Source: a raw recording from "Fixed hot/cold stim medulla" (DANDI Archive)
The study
The authors ask how neurons of the medulla represent hot and cold. Live larval zebrafish were imaged while the water flowing past them was warmed and cooled; optical planes were recorded one after another, each during its own run of the temperature sequence.

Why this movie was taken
It is one plane (index 7) of many, from fish 76, 5 days post fertilisation, nac -/-; Elavl3-H2B:GCaMP6s. It was not selected for what it shows. The indicator sits in neuronal nuclei: each small spot is a nucleus, brighter when its neuron is active. One grey panel, aimed at the medulla; neighbouring regions may be included and orientation may be rotated or mirrored. 171 frames cover 0-1068 s, each a 6.3 s average, so faster changes are blurred. Pixels 0.893 µm; fixed contrast, gamma 0.75, 0.8 px smoothing; no motion or bleaching correction; focus can drift. Approximate temperatures: 24.8 °C at start; 19.1 by 78 s; 24.9 by 105 s; 30.2 by 161 s; 33.4 by 225 s; cooling 318-417 s to 18.7; about 25 at 542-626 s; about 32 at 662-735 s; 25.7 by 809 s; about 18.3 at 926-971 s; 28.1 by 1009 s; 25.3 by 1051 s; 29.3 at end.

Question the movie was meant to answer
Does nuclear fluorescence in this plane change with water temperature, and if so where, when and in which direction?

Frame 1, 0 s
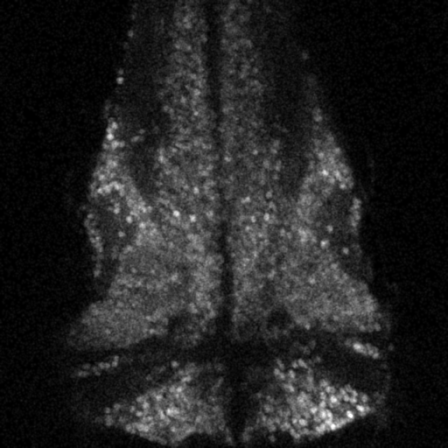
The medulla receives thermosensory information and helps turn it into movement. In larval zebrafish, earlier work shows trigeminal neurons innervating the head skin and carrying temperature signals into the hindbrain, where local neurons reshape them into heating- or cooling-related activity that can bias swimming. Here, H2B:GCaMP6s reports calcium entering neuronal nuclei, which follows spiking with seconds of lag and slow decay. The neuropil therefore looks dark, including the tracts flanking the medial cell columns.

The tapering end is probably the caudal medulla. Two columns of neurons flank the midline and widen rostrally into broad lateral wings of finely packed nuclei, probably cerebellar granule cells. Beyond a dark gap, the paired fields of densely packed neurons are probably optic tectum.

Warming and cooling of the water will test which neurons follow temperature, which respond only to its change, and in which direction. At 24.8 °C, most medullary nuclei are dim and even, while a few stand out on both sides of the midline at mid-hindbrain and along the lateral margins. The putative tectal neurons are brightest, more so on one side. One frame cannot separate ongoing firing, or a response to scan onset, from stronger indicator expression or a tilted plane, so this is only a baseline.

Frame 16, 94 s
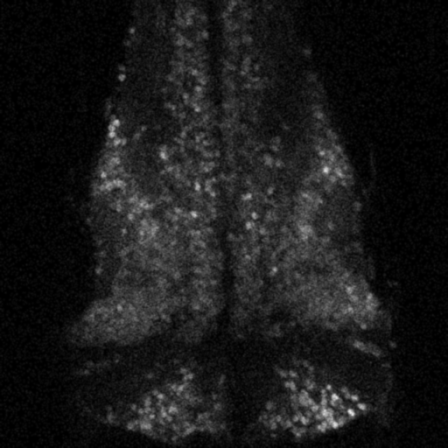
During this first cooling, neurons at the outer corners of both putative granule-cell wings probably raise their firing, making them the clearest cold candidates so far. The plane first dims until about 38 s, then slowly brightens as the water cools from 24 toward 19 °C. Between 31 and 75 s the wing corners gain about a fifth on both sides, while the medial parts of the wings stay level. Lateral hindbrain groups, the caudal columns and the tectum gain a little. A single nucleus near the midline of the rostral hindbrain also emerges as the water approaches 19 °C and still stands out in the current frame. Trigeminal input may drive these cells, but one cycle cannot exclude spontaneous activity or refocusing.

Between 82 and 94 s, as the water rewarms, every region dims together, losing roughly a quarter to a third of its signal. Ending a cold drive cannot easily explain this alone, because neurons that had hardly brightened dim too. A warmer, dimmer indicator, faster calcium pumping and tissue moving through focus are all possible; nuclei shift slightly and some lateral ones nearly vanish. The tectum's side bias persists, so it was not merely a brief response to scan onset.

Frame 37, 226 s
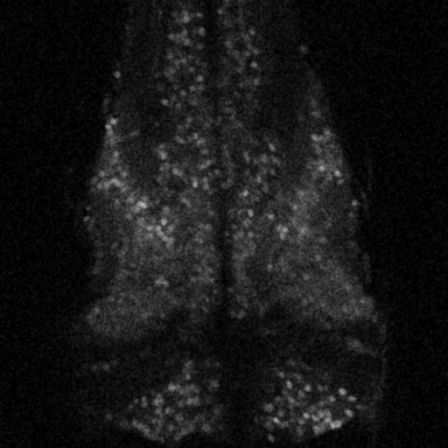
As the water warms, two small clusters flanking the rostral midline behave like warm-responsive neurons, and near 33 °C many other hindbrain neurons join them. Through rewarming, medial and tectal neurons dim, mostly before 119 s, reaching a low at 157-163 s just as the first warm step reaches 30 °C. A small chain of mid-hindbrain neurons stays visible throughout, so it probably has steady firing or strong expression.

The paired clusters are absent at 163 s and present on both sides by 170-176 s. As the water slips back toward 28.6 °C they weaken, nearly vanishing on the brighter-tectum side by 201 s, and they return by 213 s after the next warm step. Following two warm steps and the dip between them, within the seconds of lag expected of nuclear calcium, suggests warmth coding rather than one slow build-up. Between 207 and 226 s the caudal columns, mid-hindbrain clusters on both sides and tectum brighten, while the putative granule-cell wings hardly change. This selectivity argues against a uniform gain change, and bleaching or heat-dimmed GCaMP would not brighten nuclei.

Swimming or arousal driven by heat could also recruit these neurons. Nuclei shift and sharpen at 226 s, so refocusing may contribute.

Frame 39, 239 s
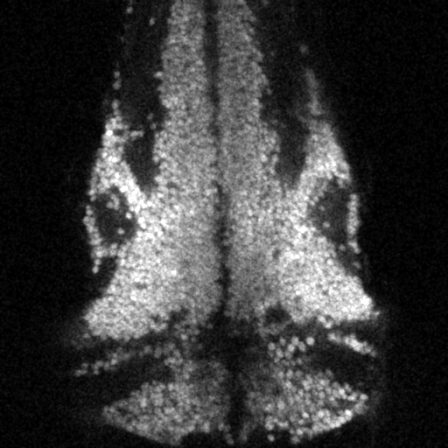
Nearly every neuron in the plane now takes part in a calcium surge far larger than the preceding changes, with the water still near 33 °C, about 20 s after it first passed 32 °C. Such recruitment looks more like seizure-like discharge or spreading depolarization than temperature coding by selected cells; heat can trigger seizures in larval zebrafish, but calcium alone cannot separate the two.

The putative tectum leads within this plane. By 232 s it has made about two-thirds of its rise, while the granule-cell wings have made about a sixth of theirs and the medial hindbrain a tenth or less. By 239 s the wings are at their peak, so their earlier silence was not lasting, and the caudal columns are bright but still about a quarter short of the level they go on to hold room for. Recruitment therefore runs from rostral to caudal, although frames 6 s apart cannot show whether activity spread continuously or ignited separately.

The regional delay and still-dark tracts argue against a gain change. Focus may have shifted, but the outlines largely hold, so previously dim nuclei probably lit up in place. The recruitment at 226 s may have been this event's prelude.

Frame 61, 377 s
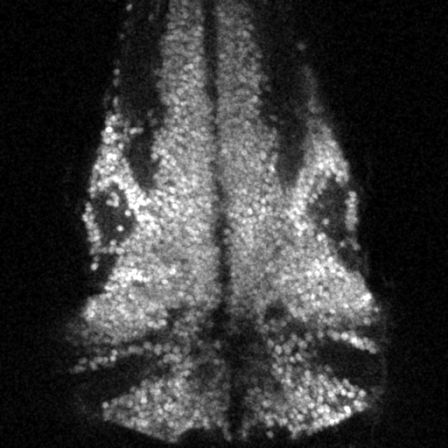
Neurons across the plane hold the calcium surge for more than two minutes, through the rest of the hot period and well into cooling. H2B:GCaMP6s decay normally takes seconds to tens of seconds, so calcium probably keeps entering or is cleared poorly. That plateau, with no visible repeated bursts, favours prolonged depolarization over a brief seizure, although 6 s averages would hide fast discharges and fluorescence does not measure voltage.

The plateau is not flat. The plane loses about a seventh of its signal by about 300 s in hot water, then partly regains it as cooling starts at 318 s. From 314 to 377 s tectal neurons brighten by over a quarter and the rostral midline by about 15%, while the caudal columns slip slightly. Cooling could be adding drive, slowing calcium pumps or brightening the indicator in regions already loaded with calcium.

By 352-377 s the putative granule-cell wings lose their even brightness and become patchy, with bright groups among dimmer neighbours, probably because recovery is uneven. Neurons beside the gap before the tectum vanish by 283-333 s and then return; focus drift probably explains them and may add to the patchiness and the rostral brightening.

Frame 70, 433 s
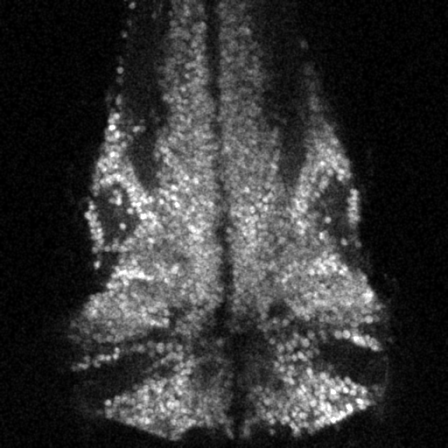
The plane now divides: the caudal columns and granule-cell wings are leaving the calcium plateau while the tectum still gains signal. Between 377 and 433 s the caudal columns lose about a quarter and the wings about a sixth, smoothly and without visible bursts, yet stay far above baseline. Tectal neurons rise by another tenth, and the rostral midline edges up until about 414 s before slipping back. The plane as a whole starts its lasting fall at about 408-415 s, as the cooling ramp ends near 18.7 °C.

The tectum's lag is therefore more than slow recovery, because something raises its signal during cooling. Cold-driven firing, slower calcium pumping and a brighter indicator are all possible. Bleaching or a global gain change would not raise one region while others fall, although drift could: neurons beside the gap sharpen over the same time.

As the background dims, mid-hindbrain neurons on both sides of the midline and bands within the wings stand out, clearest from about 415 s. Many were already bright at 377 s, so slow recovery explains them at least as well as cold-evoked firing, and this phase cannot cleanly test cold coding.

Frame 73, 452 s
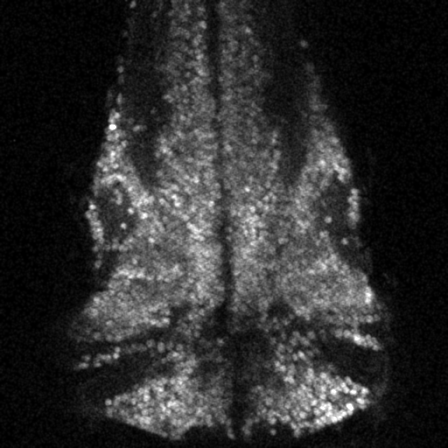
Hindbrain neurons continue to shed the calcium load left by the surge, and the tectum still lags behind. From 433 to 452 s the caudal medial columns, lateral hindbrain and putative granule-cell wings dim in each successive frame, by about a quarter overall, with no new burst, while the tectum loses less than a tenth. This steady fall looks like continued calcium clearance as excitation subsides. Tectal neurons stay bright, more so on the same side as before, which again argues against bleaching or a global gain change.

Recovery is also uneven within the hindbrain. Bright bands in the wings fade toward their surroundings, while small mid-hindbrain groups and strips beside the midline lose less and now stand out on both sides. They may still be firing, clear calcium slowly or express more indicator.

The wing bands fade while the water is held near 18.4 °C, so steady cold does not sustain them. A response to the cooling itself, now adapting, remains possible, but nearby neurons dim too, and shared recovery explains this more simply.

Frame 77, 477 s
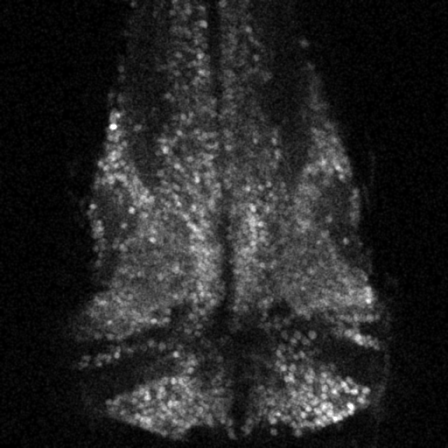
Calcium recovery is now breaking the hindbrain's near-uniform plateau into individual neurons. From 452 to 477 s most caudal and mid-hindbrain nuclei dim steadily, with no burst or sudden silencing, while scattered neighbours hold their signal. The caudal column opposite the brighter tectum shows more bright nuclei, but it was already about a quarter brighter during the plateau. That side bias therefore reflects expression, load or the tilt of the plane more than slower recovery. The strips flanking the rostral midline persist on both sides; they may still be firing, clear calcium slowly or express more indicator.

The tectum is probably beginning to recover too, losing about a fifth of its signal: its medial neurons and those beside the gap dim, while many lateral ones stay bright. Its lag is therefore a delay, not a permanent exemption.

The transverse band in one granule-cell wing dissolves by 471-477 s. The water is still held near 18.4 °C, so neither the end of cold nor warming can explain it. Shared recovery, or adaptation of a response to the earlier cooling, remains. Slight focus drift may add to the fading at the lateral edges.

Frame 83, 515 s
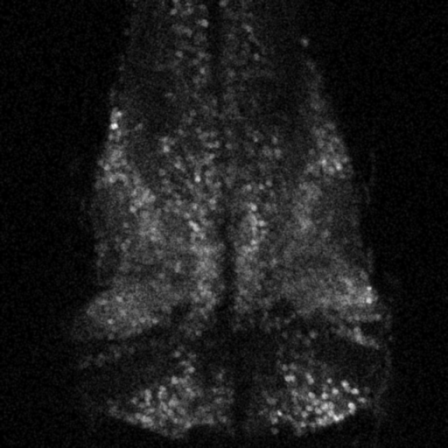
The tectum is now clearly recovering, confirming that its lag was only a delay: the region that led the surge is among the last to shed its calcium. From 477 to 515 s its signal nearly halves on both sides, first next to the gap and medially, with no intervening burst. Single bright neurons, mostly in the lateral part of the brighter side, are left among faded neighbours. This cell-by-cell pattern suggests that firing or calcium clearance differs between neighbouring neurons, though uneven indicator expression could also contribute.

Hindbrain neurons keep dimming too. Both caudal medial columns thin to scattered nuclei, while the mid-hindbrain groups and rostral midline strips persist.

The decline began in the cold hold, so warming was not needed to start it. But the water leaves 18.4 °C at about 497 s, and the loss then speeds up, from about 1% to about 2% of the remaining signal per second. Warmth may speed calcium pumps, dim the indicator or end a cold-related drive on top of recovery. Many surviving nuclei hold their positions, supporting real calcium loss, although nuclei vanishing along the lateral hindbrain edge suggest some focus drift.

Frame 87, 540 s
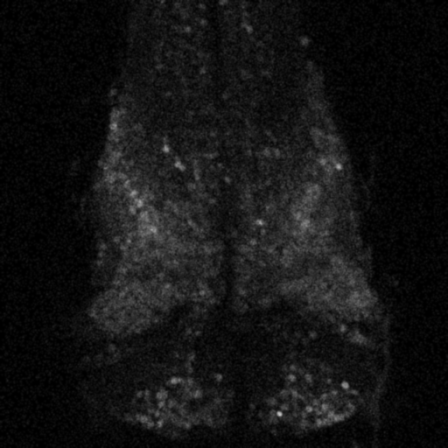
The last strong holdouts are now losing their calcium load, and the hindbrain is approaching its pre-surge state. From 515 to 540 s the caudal columns and mid-hindbrain groups lose about half their signal and the rostral midline strips more, merging into their surroundings by 534-540 s. Because these strips fade too, strong indicator expression alone cannot explain why they stood out; prolonged firing or slow calcium clearance fits better. The granule-cell wings keep a more even, moderate glow, so they now outlast the medial columns.

Tectal neurons also dim on both sides, leaving a few bright single cells. The small mid-hindbrain chain stands out again at 540 s, probably the one visible before the surge, which suggests these neurons came through it and again fire steadily or express strongly.

This is the fastest fall since the surge, and it comes while the water rewarms from about 21 to 24.5 °C. A similar shared dimming accompanied the first rewarming, before any surge, so recovery alone is not enough. Faster calcium pumping, loss of a cold-related drive and a dimmer indicator could each add to it, as could slight defocus.

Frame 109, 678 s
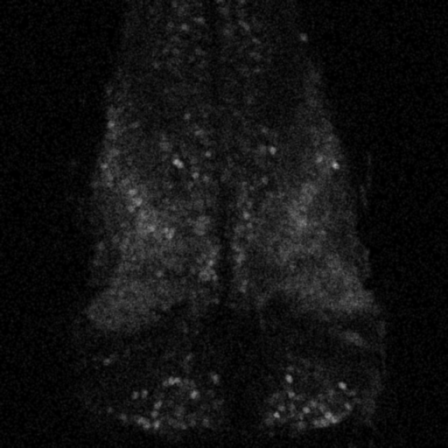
The second warming recruits hindbrain neurons again, so the circuit has regained the ability to respond after the surge. While the water sits near 25 °C, most of the medulla stays dim. At 653 s, as it warms, a small cluster beside the rostral midline brightens on the side opposite the brighter tectum. By 678 s, near 32 °C, strips on both sides of that midline, scattered mid-hindbrain neurons and the caudal columns stand out, while the putative granule-cell wings do not brighten. This resembles the 182-226 s recruitment and strengthens the case for a warm response, perhaps trigeminally driven, though heat-evoked swimming or arousal could produce it too.

Tectal neurons on the brighter side already stand out at 635-653 s, while their partners do so only by 678 s.

The mid-hindbrain chain loses and regains members, weakening my steady-firing reading; focus drift is likely and may sharpen some nuclei at 678 s. No second surge has appeared.

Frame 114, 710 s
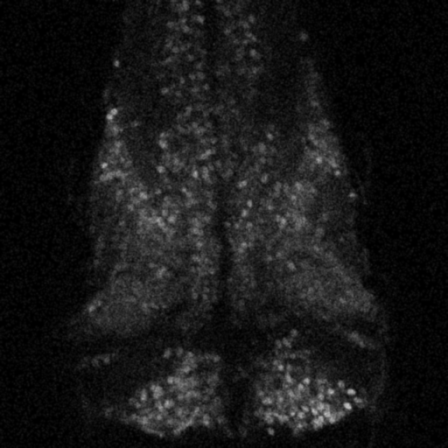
A second surge is probably starting in the tectum, after nearly 50 s of water held near 32 °C. Because the temperature is roughly steady, accumulated heat or a slow rise in excitability explains the timing better than the onset of warming.

Hindbrain recruitment comes first and is gradual: little changes until 691 s, then more caudal-column and mid-hindbrain neurons brighten on both sides through 704 s. Between 704 and 710 s, most tectal neurons light up on both sides within one frame, and the lateral hindbrain clusters strengthen, while the putative granule-cell wings stay mostly dim. The first surge had the same order, which supports reading the 226 s recruitment as a prelude. Abrupt tectal ignition suggests recurrent excitation crossing a threshold, perhaps with heat-weakened inhibition.

Around 697 s, the bright mid-hindbrain pair fades and new nuclei appear beside the gap, so focus drift probably contributes, but it would not readily brighten the whole tectum in place.

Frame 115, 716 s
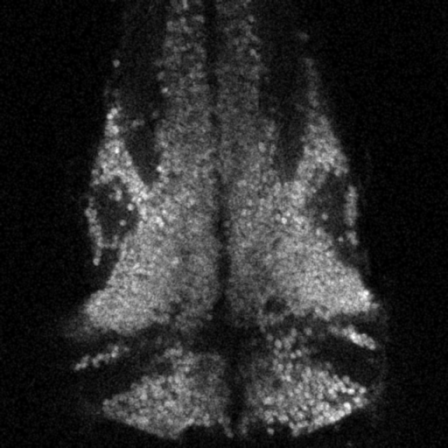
The tectal ignition has become a second plane-wide calcium surge, confirming the start suspected at 710 s. Within about 6 s, nearly all hindbrain neurons join. The putative granule-cell wings, mostly dim until now, become some of the brightest tissue, and the lateral strings of neurons fill in on both sides. The caudal medial columns brighten more modestly, which could mean activity is still arriving there, or only that their calcium rise or indicator expression is lower.

Tectum first, wings a frame later, repeats the first surge. Both surges ignited in water near 32-33 °C, so heat is now a stronger candidate trigger, although two events cannot exclude a slow intrinsic cycle. The delay is not fixed: the first came about 20 s after the water passed 32 °C, this one about 50 s after it settled near 32 °C. The circuit probably crosses a threshold beyond which excitation sustains itself; seizure-like discharge and spreading depolarization both remain possible.

The tracts stay dark and several lateral nuclei hold their positions, so neither a gain change nor defocus explains this. Neurons that stood out during warming are now swamped, hiding any temperature coding.

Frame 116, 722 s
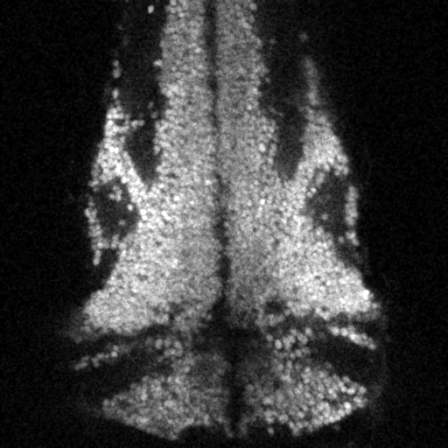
The second surge has now reached the caudal medulla, giving a rostral-to-caudal order: tectum by 710 s, granule-cell wings at 716 s, caudal medial columns at 722 s. Between the last two frames nearly every caudal-column neuron brightens on both sides, right down to the tapering end, and the mid-hindbrain rises too. The columns' modest signal at 716 s was therefore mainly a delay, not a lasting limit of expression or calcium rise. Tectal neurons hardly change, so they are probably already near their plateau.

Excitation may be passing down descending pathways or spreading locally as depolarization. The order fits both, and slower nuclear calcium entry in some neurons could mimic a delay.

Water is still near 32 °C, so no temperature step drives this phase. The columns keep their outlines and the tracts stay dark, which argues against refocusing as the main cause, although a few nuclei beside the gap have sharpened.

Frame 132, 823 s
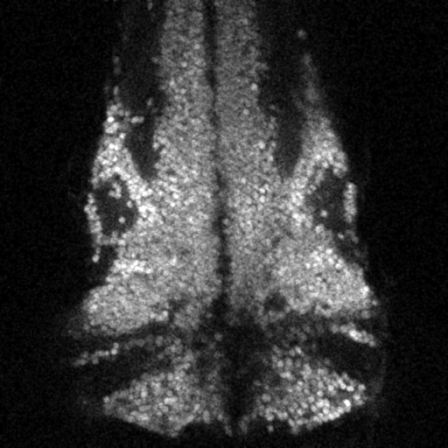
Neurons across the plane hold the second calcium surge for over a minute while the water, from 735 s, cools from about 32 °C toward 25 °C, so cooling again does not end it promptly. The caudal columns lose about a fifth by 754 s and then hold. From 754 to 792 s, with cooling, the plane brightens slightly and the tectum by about a tenth, a smaller version of the rise during the first cooling plateau. Cold-linked drive, slower pumps or a brighter indicator could cause it.

From about 798 s the hindbrain begins a slow, uneven recovery, with the columns turning grainier and the putative granule-cell wings breaking into bright groups among dimmer neighbours by 804-823 s. One wing again keeps a bright transverse band, as in the first recovery. This repetition suggests that local circuitry, calcium clearance or indicator expression sets the order, although cooling accompanied patchiness both times. Many tectal neurons stay bright, especially laterally on the usual side, so the leader again lags.

Neurons beside the gap fade between 722 and 754 s, as during the first plateau, and only partly return. Focus drift is likely; its recurrence could reflect tissue swelling, which accompanies spreading depolarization elsewhere, but movement or temperature-driven drift would look the same.

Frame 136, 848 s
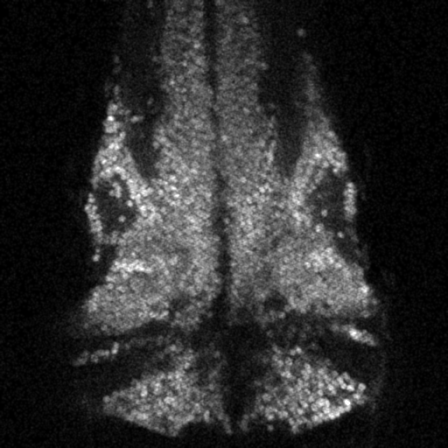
Hindbrain neurons keep unloading the second surge's calcium. From 823 to 848 s the caudal columns, mid-hindbrain and putative granule-cell wings lose about a quarter of their signal, gradually and with no new burst. Scattered mid-hindbrain neurons on both sides lose less and begin to stand out, as in the first recovery, probably through residual firing, slow clearance or stronger expression.

The tectum lags again, losing only about 5% on each side. The transverse band persists in one wing as the other wing's bright patch fades, so neighbouring populations still recover at different rates.

The lasting fall began nearly 90 s after ignition this time, with the water near 27 °C, against roughly 180 s before, with the water near 19 °C. Neither a fixed timer nor one threshold temperature fits both. The second surge may have been weaker underneath, or the circuit less able to sustain it, but two events prove little. Any cold response remains masked.

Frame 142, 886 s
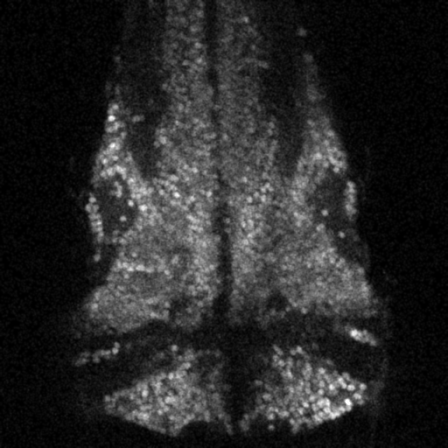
Hindbrain neurons continue shedding the second surge's calcium, and the pattern of the first recovery is returning. From 848 s the columns and putative granule-cell wings lose another fifth to a quarter, with no new burst, but the fall slows and nearly stops by 880-886 s as the water starts to cool. Neurons flanking the rostral midline and mid-hindbrain groups on both sides lose less, so they emerge from their surroundings. The caudal column opposite the brighter tectum again keeps more bright nuclei than its partner. Repetition points to stable local differences in excitability, calcium clearance or expression, though a tilted plane could also give a fixed side bias.

Lateral tectal neurons still hold their signal, while some medial ones and those beside the gap fade, partly perhaps through drift.

The water stays near 24.5 °C until 867 s and only then cools toward 23 °C, whereas the comparable stage last time came in water held near 18.4 °C. Recovery therefore needs neither deep cold nor rewarming. The wing's transverse band also thins while the water cools, which weakens the idea that cold sustained it. Smaller cold responses could still be masked.

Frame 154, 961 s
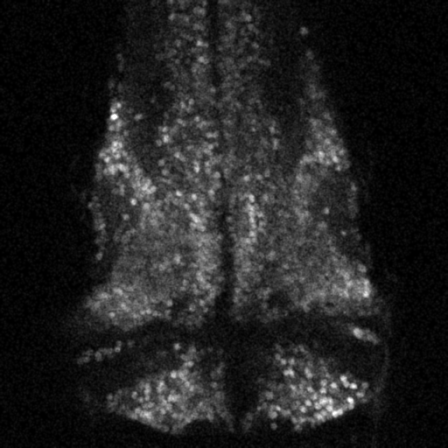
Cooling interrupts recovery from the second surge, and the wing-corner neurons that brightened in the first cooling brighten again. From 886 to about 925 s, as the water falls toward 18.6 °C, the outer corners of both putative granule-cell wings gain about 15-20% while the medial parts of the wings keep dimming. The tectum and caudal columns gain under a tenth. Two cooling ramps giving the same corners on both sides make these the best cold candidates here, though temperature-linked drift could also repeat.

Once the ramp ends and the water is held near 18.3 °C, from about 930 s, the whole plane dims again with no burst. Continued recovery, or adaptation to steady cold, would look like this. The caudal columns thin to scattered bright nuclei, leaving mostly lateral single cells bright in the tectum.

A short row of neurons beside the midline, on the brighter-tectum side, emerges from 924 s and holds while its neighbours fade; slow clearance could explain it. The wing's transverse band dissolves by about 936-949 s, roughly 225-235 s after ignition. It took nearly as long after the first surge and also vanished in a cold hold, so intrinsic recovery and steady cold cannot be separated. Lateral strings fade and nuclei shift, so focus has probably moved somewhat.

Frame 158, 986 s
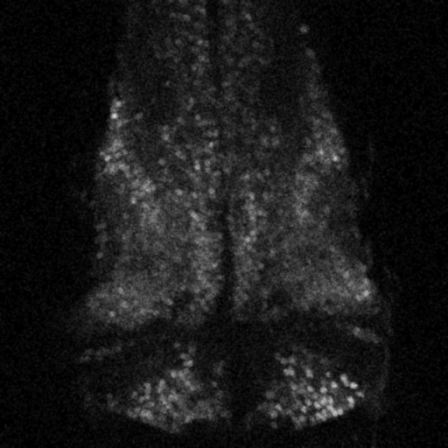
The plane loses calcium signal faster as the water leaves its cold hold and rewarms. The fall runs at about 1% per second to 967 s and steepens to more than 2% per second by 980-986 s. From 961 to 986 s the medial columns, rostral midline strips, putative granule-cell wings and tectum all lose between a third and two-fifths. The candidate cold-activated row beside the midline holds until about 974-980 s, then fades to a few weak nuclei, and the wing corners dim with everything else. That timing suits neurons losing cold drive, but their neighbours fade too, so it is not selective evidence.

A similar shared dimming accompanied both earlier rewarmings from the cold, at 82-107 s and 503-540 s, the first of them before any surge, so surge recovery alone does not explain it. Warmth could speed calcium pumps, reduce GCaMP brightness or end a broad cold-related drive. Tissue movement is a strong rival: nuclei blur around 974 s, and the lateral strings weaken.

Lateral tectal neurons on the usual side remain the brightest cells only because they started brighter; they lose the same share, so a common change in fluorescence is possible. No warm recruitment or third surge is visible yet.

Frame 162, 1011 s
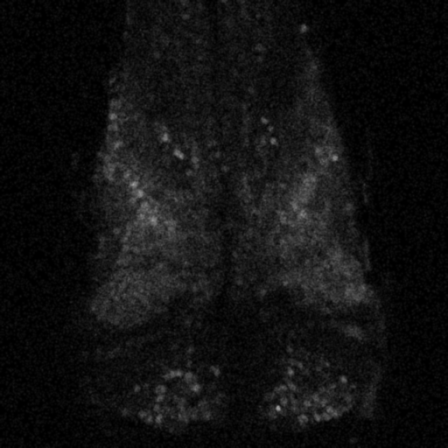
Calcium signal falls across nearly the whole plane during this rapid rewarming from about 21 to 28 °C, leaving the medial columns almost featureless by 1011 s, while the putative granule-cell wings keep a low, even glow. The medial columns and tectum lose about half of what remained, the wings about a third, and the fall stops by about 1005-1011 s, as the ramp ends. This third shared dimming on rewarming favours a temperature-linked effect added to surge recovery: faster calcium pumping, loss of cold drive, heat-dimmed GCaMP or thermal focus drift. Different tectal nuclei becoming prominent makes focus drift a substantial part.

Against this fall, small chains of mid-hindbrain neurons emerge on both sides, faintly at 1005 s and clearly at 1011 s. Bilateral brightening is compatible with warming-driven firing, and heat-dimming cannot explain it. However, a chain here also stood out near 163 s and 540 s, at different temperatures, so refocusing onto strongly expressing or steadily active cells remains plausible. The paired clusters beside the rostral midline are not yet visible, and no third surge appears.

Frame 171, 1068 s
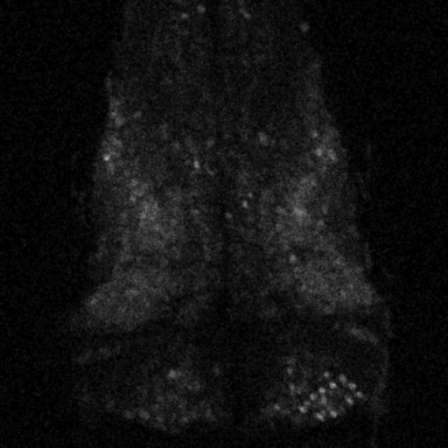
Small groups of hindbrain neurons are recruited briefly after the rewarming and then fall quiet, or leave focus. The paired clusters flanking the rostral midline, absent at 1018 s, appear on both sides by 1030 s, while the water is near 28 °C, peak near 1043 s and fade by 1055-1062 s. They also appeared after the earlier warm steps and weakened when the water cooled back, so a lagging warm response is now a good reading of these cells. The mid-hindbrain chains stay bright over the same time, gain members near the midline by 1043 s, and fade from 1049 s, leaving a few cells by 1068 s. The water fell to about 25 °C by 1051 s. The final rise to 29 °C recruits no clear new group, but nuclear calcium may lag.

Focus drift remains a rival: the wings' edges shift, and by 1055-1068 s a lattice of lateral tectal neurons sharpens on the usual side while their partners dim, as a tilting plane would produce. Local tectal firing is also possible.

No third surge appears. Both surges ignited in water near 32-33 °C, and here it reached only 28-29 °C, which fits heat as the trigger without proving it.

